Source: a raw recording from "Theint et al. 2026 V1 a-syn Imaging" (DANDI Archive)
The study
Lewy body dementias involve alpha-synuclein aggregates in cortical neurons and impaired visual perception. The authors inject alpha-synuclein pre-formed fibrils, which seed aggregates, or a control solution into primary visual cortex (V1) of Thy1-jRGECO1a mice, then image them awake through a cranial window over the following months.

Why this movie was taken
It is one of many recordings used to measure spontaneous and visually evoked activity. Mouse 13, head-fixed, 3 months after injection; fibrils or control is not stated. Two-photon imaging, upper layers of V1. jRGECO1a brightens in neurons and their processes when they fire; it does not report aggregates. Left: fluorescence. Right: rise above each pixel's 30th percentile in this clip, 0% (black) to +81% (white), smoothed, dim pixels damped; faint flickering grain is photon noise. By protocol, gratings in one of 8 directions appear for 1 s, with 3 s of gray between; onsets and directions are not in the file. Raw frames 469-1068 of 1500 at 10 Hz, 4 averaged per frame (0.4 s); 150 frames, 0-59.6 s. Pixels 1.1 µm. Rigidly aligned; motion in depth remains; bleaching uncorrected. Nobody chose this clip for its content.

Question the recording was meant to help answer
How does cortical alpha-synuclein pathology affect spontaneous and visually evoked neuronal activity?

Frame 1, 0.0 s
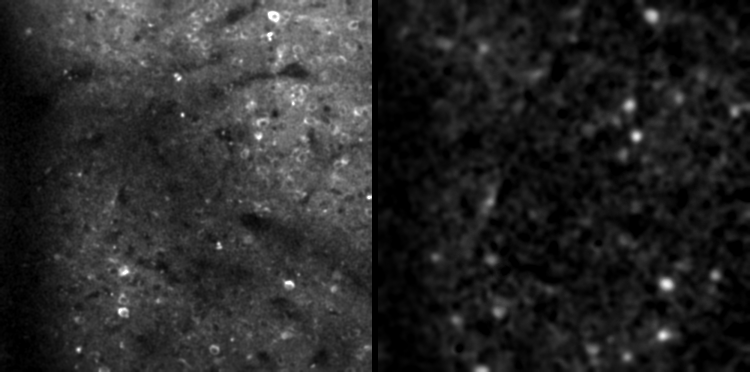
The excitatory neurons of upper-layer V1 are in a sparse firing state, with about a dozen well-separated spots elevated above their own quiet level while most somata and the surrounding neuropil sit near baseline. The Thy1 promoter drives jRGECO1a mainly in pyramidal cells. The sensor stays largely out of the nucleus, so many somata appear as rings, set in a haze of dendrites and axons and interrupted by blood vessels, which carry no sensor and shadow the tissue below. Spikes open voltage-gated calcium channels, and calcium binding brightens the sensor; in Thy1 lines the signal then halves within about 0.1 to 0.2 s, and within 0.4 s after viral expression [PMC6181368], so cells bright now fired at most shortly before the clip began.

In mouse V1 generally, thalamic and recurrent input drives cells tuned to grating direction, while inhibition keeps firing sparse. The study asks whether seeded alpha-synuclein pathology alters this balance, but this animal's treatment is unknown and aggregates are invisible here.

The two strongest responses in the close-up are compact and soma-sized, with quiet tissue between them, which argues against a population-wide burst. A faint elongated signal elsewhere is possibly a dendrite, though residual motion could mimic it. A few very bright cells, which look filled partly because they exceed the display range, may have high resting calcium or simply more sensor. Whether a grating is on cannot be told.

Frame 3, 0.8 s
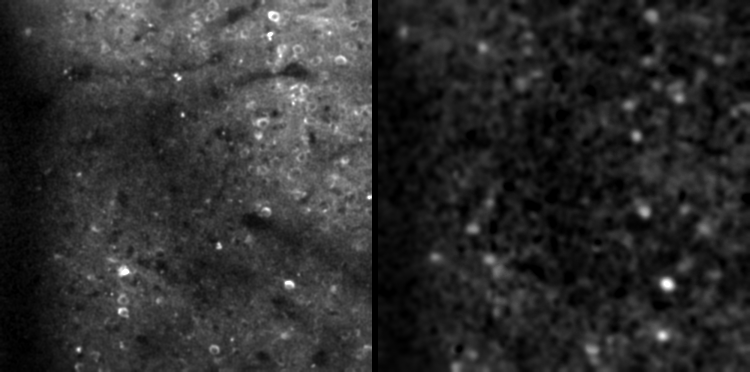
The active set of neurons is turning over: some cells are clearing calcium while others begin to fire. A soma beside the large vessel shadow in the lower half of the field is near baseline through 0.4 s, then appears at 0.8 s as a bright ring. This fast onset fits a short spike burst letting calcium into its cytoplasm, although a shift in depth could also bring a cell at a vessel edge into focus. Meanwhile, several cells active at the start fade, including the pair in the upper field, probably as calcium is pumped out and the sensor releases it.

The strongest responder stays bright throughout, so repeated spiking probably replenishes its calcium, though slow clearance could contribute. Faint, diffuse elevation also spreads through the neuropil around the newly active cell, perhaps from shared input to dendrites and axons. A grating onset or a spontaneous change in network state could explain this; one weak rise cannot distinguish them.

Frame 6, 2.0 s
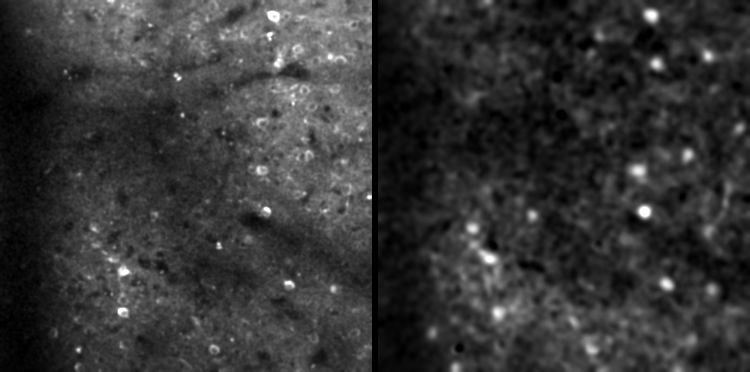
More of the V1 network is now active, with neurons joining at different times rather than in one synchronous burst. A lower-left soma jumps at 1.2 s and then declines, as expected of a brief burst followed by calcium clearance. The soma beside the vessel shadow rises only a little more at 1.2 s and brightens further at 1.6 and 2.0 s, so it probably kept spiking. A cell just above it switches on at 1.2 s and stays elevated, while the earlier strongest responder dims only slightly and so probably keeps firing too.

The lower-field neuropil also rises from 1.2 s, probably reflecting shared synaptic or axonal activity around these cells. A grating or an arousal-related change in state could drive both. Some of the change is probably a shift in depth: a ring-shaped soma in the lower left largely disappears by 1.6 s, and the elongated signal nearby at 2.0 s borders a dark patch, so it is weak evidence of firing.

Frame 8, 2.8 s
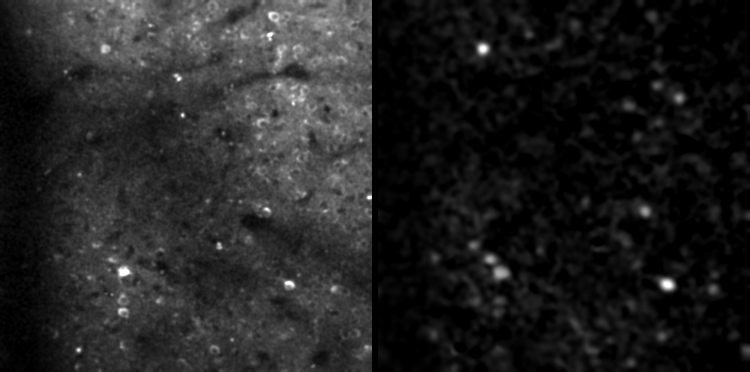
The network is falling back toward its quiet state, as neuropil and most active somata lose calcium together. The diffuse lower-field elevation largely drops by 2.4 s, along with the cell just above the soma beside the vessel shadow. That soma declines more gradually through 2.8 s, consistent with spiking slowing or stopping while calcium is pumped out. A shared input, sensory or state-related, probably weakened. A fall within one 0.4 s frame is within reach of this sensor, which halves in about 0.1 to 0.2 s in Thy1 lines [PMC6181368], so speed alone does not require movement. A small depth shift probably adds to it, because a ring-shaped soma at lower left comes into view by 2.8 s without a strong calcium rise and tiny, steady bright spots also change slightly, so the earlier neuropil rise may not have been purely synaptic.

Individual neurons still act independently. An upper-left soma rises weakly at 2.4 s and strongly at 2.8 s, probably a new spike burst, while a lower-right soma stays bright. Firing thus becomes sparser rather than ceasing. The end of a grating would fit, but cannot be confirmed.

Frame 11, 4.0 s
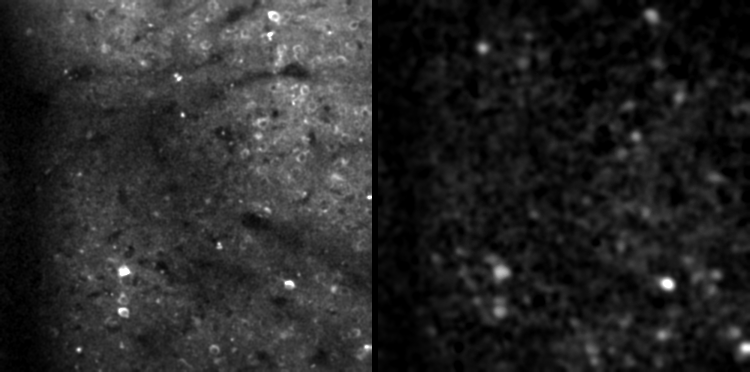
V1 is staying sparse but changing which neurons fire. The upper-left soma fades quickly by 3.2 s and then lingers faintly, as expected if its burst ended and calcium is being cleared. A bright soma near the upper edge builds from 3.2 to 3.6 s, a cell below it flashes at 3.6 s and is mostly gone by 4.0 s, and one at the lower-right edge becomes strong, suggesting bursts of different lengths.

The soma beside the vessel shadow rebounds at 3.2 s and then falls by about half by 4.0 s, still roughly a third above its quiet level. Its earlier decline was therefore probably a pause in spiking rather than the end, and it may still be firing slowly. The lower-right soma stays high throughout, probably through continued firing.

Weak, diffuse neuropil elevation returns at 3.6 s and persists, perhaps reflecting shared input or a small depth shift. It comes about 2.4 s after the earlier rise, less than the 4 s grating cycle, so both cannot be grating onsets.

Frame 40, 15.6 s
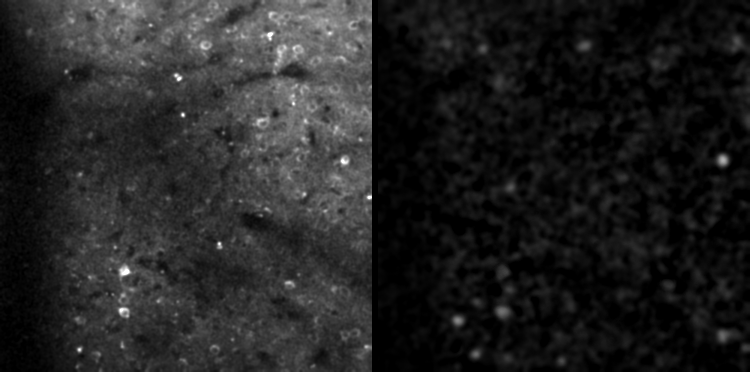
V1 is activated in step with the 4 s grating cycle, with a quiet interval after each pulse. Lower-field neuropil peaks near 5.6, 9.2 and 13.2 s, each about 4 s after the last, and the tissue is almost silent near 6.4, 10.8 and 14.8 s. Together with the 1.2 s rise that makes four pulses on one schedule, which strongly favours visual drive. A weaker, more diffuse elevation tends to build about 1 s ahead of each peak.

Each pulse has its own cells. The soma beside the vessel shadow is very strong at 5.6 s, weaker at 9.6 s and faint around 13 s. Upper-right and right-edge cells respond at 9.2 to 9.6 s, and a lower-left group at 13.2 s. A few somata outlast the 13.2 s neuropil peak, which is mostly gone by 13.6 to 14.0 s: two near the lower-left edge stay bright, and one in the central field appears only at 13.6 s and has faded by 14.4 s. A shift in depth poorly explains these separate time courses.

The once-strong lower-right soma falls by 6.8 s, rises again at 8.4 to 8.8 s, before that cycle's peak, and has cleared most of its calcium by 15.6 s. A right-side soma active at 12.8 to 13.2 s fires again at 15.6 s, so some firing lies outside the evoked pulse.

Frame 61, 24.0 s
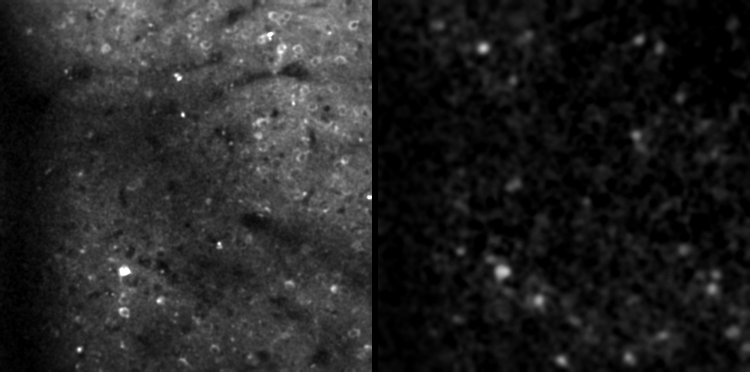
V1 goes through two more shared activations on the 4 s schedule, near 17.6 and 22.0 s, each with its own set of cells. At 17.2 s the cell just above the soma beside the vessel shadow, active at 1.2 s, more than doubles its brightness, and the vessel-side soma follows at 17.6 s with several right-side cells. The network is then nearly silent from 18.4 to 19.2 s, the quiet phase seen after the earlier pulses. A few somata, including the lower-right one, are active by 20.4 s, ahead of the next pulse.

By 21.6 s three well-separated cells light up strongly, among them the soma beside the vessel shadow. Neuropil peaks at 22.0 s and these somata fade by 23.2 s, as expected of a brief burst followed by calcium clearance. This is five grating cycles after the 1.2 s rise, which strengthens the case for visual drive, though arousal or movement could also contribute.

A local shift in depth is possible: two very bright lower-left cells drop below baseline at 21.2 to 21.6 s. Tiny, steady bright spots nearby change much less, so any shift is probably small. The upper cell then stays elevated through 24.0 s, but it reaches the display limit, so its spiking cannot be judged. A nearby soma active at 20.0 s and an upper-left soma rise by 24.0 s, probably new bursts.

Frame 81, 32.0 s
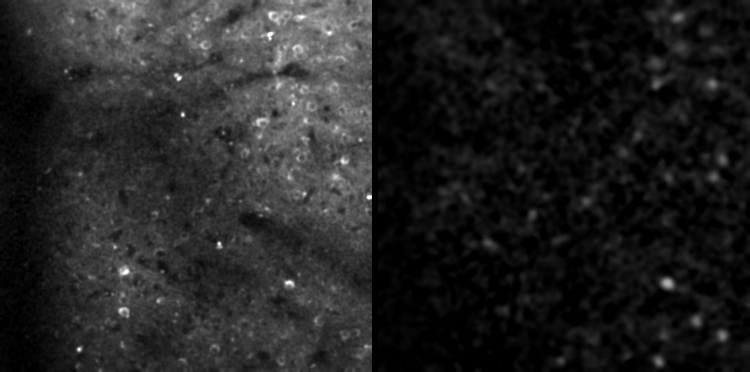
V1 passes through two more shared activations, near 25.6 and 29.2 s, and is sparse again by 32.0 s. In the first, the soma beside the vessel shadow and one at the lower-left edge more than double their brightness, and the tissue is silent by 26.8 s. A few neurons in the right-centre field then fire weakly from 28.0 s, with faint, diffuse elevation by 28.4 s, much like the weaker rise at 24.4 to 24.8 s that led into the previous pulse. By 29.6 s several well-separated somata are strongly active, including one near the upper right edge, and lower-field neuropil is raised. That soma fades from 30.0 s while a central cell peaks, suggesting bursts of different timing. The vessel-side soma responds only weakly this time.

The 29.2 s rise comes seven grating cycles after the one at 1.2 s, fitting visual drive. The early, weaker elevation also keeps to the cycle, so it may not be independent spontaneous activity.

The central cell's near-disappearance by 30.4 s is fast, but within reach of this sensor if spiking stops. The upper bright lower-left cell drops below baseline at 29.6 s, so a local focus change remains possible. The lower-right soma, below the large vessel shadow, is active at 28.4 to 28.8 s, 30.4 s and again around 32.0 s, probably in separate bursts.

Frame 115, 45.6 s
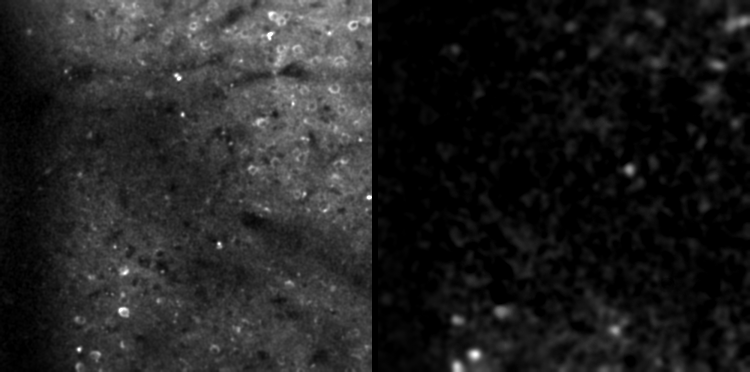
V1 keeps producing brief shared activations every 4 s, and groups of neurons seen earlier now return. The soma beside the vessel shadow fires strongly at 33.6 and 37.6 s. At 41.2 to 42.0 s upper-right and right-edge somata are active with lower-left neuropil, as they were at 9.2 to 10.0 s. At 45.2 to 45.6 s activity sits mainly in lower-left somata and one central soma, much the same group as at 13.2 to 14.0 s, while the vessel-side soma barely responds in either. Both recurrences come 32 s, or eight grating cycles, later, as expected if the eight directions run in a fixed order and each drives its own tuned cells. Arousal or movement would not readily recall the same neurons on that schedule, though focus may alter the size of their rises.

By 42.4 s nearly everything is at or below baseline. This matches the quiet phase after the other pulses, and jRGECO1a in Thy1 mice halves within about 0.1 to 0.2 s [PMC6181368], so it can be a true lull in firing rather than a depth shift.

Diffuse elevation returns from 43.6 s, when the lower-right soma fires again, peaking around 44.0 s. Similar weak rises have preceded earlier pulses, so this one also belongs to the cycle. Whether it reflects activity during gray or a first response to the grating is open.

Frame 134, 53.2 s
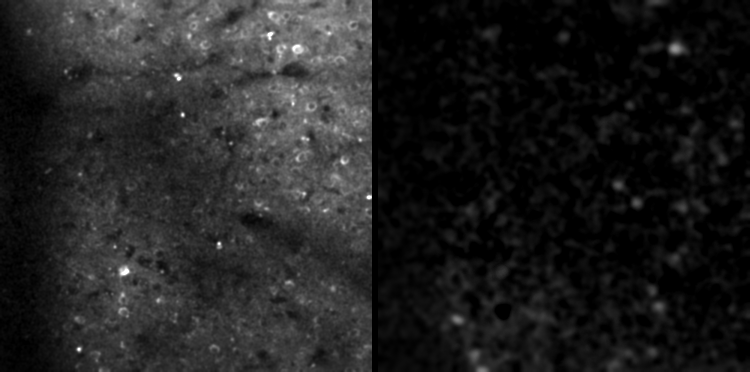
V1 goes through one of its clearer shared activations of this clip, and it repeats one seen 32 s earlier. At 49.2 s a few right-centre somata are strongly lit above raised lower-field neuropil. The brightest is a neighbour of the central soma active at 45.6 s, and it is the same cell that led the response at 17.2 s. The soma beside the vessel shadow follows at 49.6 s, as it did at 17.6 s, and several right-side cells recur too. Different latencies within one pulse fit shared input recruiting neurons at different times. A return of the same cells in much the same order after eight grating cycles is strong evidence of direction-selective visual drive.

Almost all of this is gone by 50.4 s, and most tissue sits at or below baseline at 50.8 to 51.2 s. A second is ample for the sensor to clear, and the same lull follows the other pulses, so this is probably mainly reduced firing, with at most a small contribution from depth. One lower-right soma, lit at 49.6 s but not 50.4 s, returns then, probably a second burst.

The weaker diffuse elevation at 52.0 s falls at the same point in the cycle as the earlier rises before a pulse. At 53.2 s an upper-right soma newly brightens, probably firing. The lower bright cell at lower left has dropped below baseline, possibly through a local focus change.

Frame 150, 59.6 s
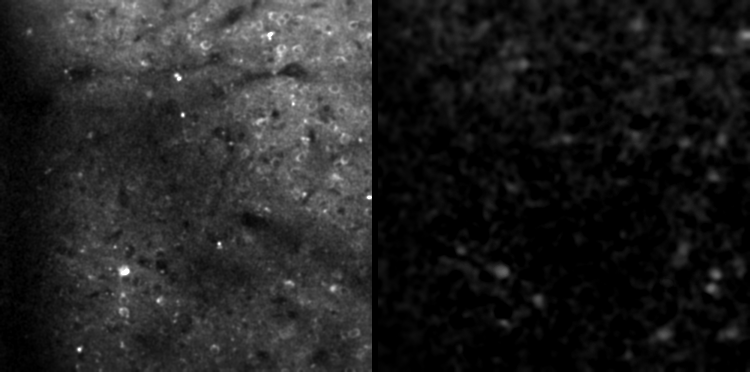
V1 ends the clip in the same cycle of a weak early rise, a brief activation of particular cells, then near silence. At 53.6 s neuropil is hardly raised, but the soma beside the vessel shadow and several cells that fired together at 21.6 to 22.0 s fire again, eight cycles later. At 55.6 s several separate upper-right somata are lit amid diffuse elevation, and most fade by 56.0 s. Weak elevation spans most of the field at 56.8 s, then persists in the lower field through 58.0 s. The lower-left edge soma active at 25.2 to 25.6 s returns at 57.2 to 57.6 s, again 32 s later.

Two neighbouring neurons show that cells within one pulse fire at different times. The soma just above the vessel shadow peaks at 57.6 s and fades, while one above it brightens until 58.0 s, so they probably spiked at different latencies. Both are gone by 58.4 s, and the field is silent at 58.8 s.

Diffuse elevation favours the upper field at 55.6 s and the lower field at 57.6 s. Tissue tilting through focus could mimic this, but tiny, steady bright spots show no matching cycle, so earlier input to one part of the field is at least as likely. At 59.6 s the upper bright lower-left cell rises beside a dark streak, which suggests some local motion. This clip cannot show whether pathology altered the activity.

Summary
Excitatory neurons of upper-layer V1 fire sparsely: synaptic input drives spikes, calcium enters and jRGECO1a brightens, then cells clear it. The whole field follows the 4 s grating cycle. Neuropil and somata rise near 1.6 s and about every 4 s after that until 57.2 s, and after the first pulse the tissue falls nearly silent before each next one. Average fluorescence swings by about 12% over the cycle, in rough proportion to tissue brightness, so stray screen light is unlikely to explain most of it. A weaker diffuse rise, as at 24.8, 43.6 and 52.0 s, recurs about 1 s or more before the main peaks and belongs to the same cycle.

The soma beside the vessel shadow rises near 1.6, 6, 9.6, 13.5, 18, 22, 26, 30, 33.6, 37.6, 41.5, 49.6, 53.6 and 57.6 s: nearly every cycle, weakly on some and without a clear response near 45.6 s. The soma above it responds mainly near 1.6, 17.5, 37.3 and 49.3 s. The particular cells active at one pulse tend to return 32 s, or eight cycles, later. The abrupt falls between pulses do not require movement, because this sensor halves within about 0.1 to 0.2 s in Thy1 lines [PMC6181368]. Small depth shifts still occur, mostly in the first 3 s.

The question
Not answered. The treatment is not stated, there is no comparison animal or earlier session, and aggregates are invisible, so no feature can be assigned to pathology. The movie does show that V1 in this mouse still has reliable, cell-specific visual responses: population patterns 32 s apart correlate at about 0.65, against -0.3 to 0.1 at other multiples of the cycle. Firing outside the main pulse also occurs, as at 2.8 and 15.6 s. Without onsets, directions or motion records, spontaneous activity cannot be cleanly separated from responses to the start or end of a grating. An answer needs response rates and tuning compared between fibril and control mice over months.

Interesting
1. The same groups of neurons return after eight cycles: lower-left cells at 13.2 and 45.2 s, right-centre cells at 17.2 and 49.2 s, and another set at 21.6 and 53.6 s. This suggests that the eight directions run in a fixed order and that each drives its own tuned cells, beside broader cells such as the vessel-side soma. The recurrence is secure; the fixed order is an inference. Align responses to the stimulus log.

2. Some neurons, including the lower-right soma, are brightest 0.4 to 0.8 s before the main pulse and dimmer during it in nearly every cycle, and the pattern at that time is not repeated after 32 s. They may be active during gray and suppressed by gratings, or respond to grating onset while the main pulse comes later. Among cells of the main pulse, the selective cell tends to lead the vessel-side soma by about 0.4 s (17.2, 37.2 and 49.2 s). The timing is fairly secure for the first group and weak at one-frame resolution for the second. Use recorded onsets, faster imaging, and pupil and running records.

3. Several tiny, very bright spots scarcely change after the first 3 s, and show no 4 s cycle. They may be lysosomal sensor, known for jRGECO1a [PMC4846379, PMC6181368], or autofluorescent material. A very bright lower-left cell, often beyond the display range, may be stressed, high in calcium or rich in sensor. Confidence is moderate that the spots are not spiking, low on cause. Test with a second emission channel, then lysosomal and phospho-synuclein staining.

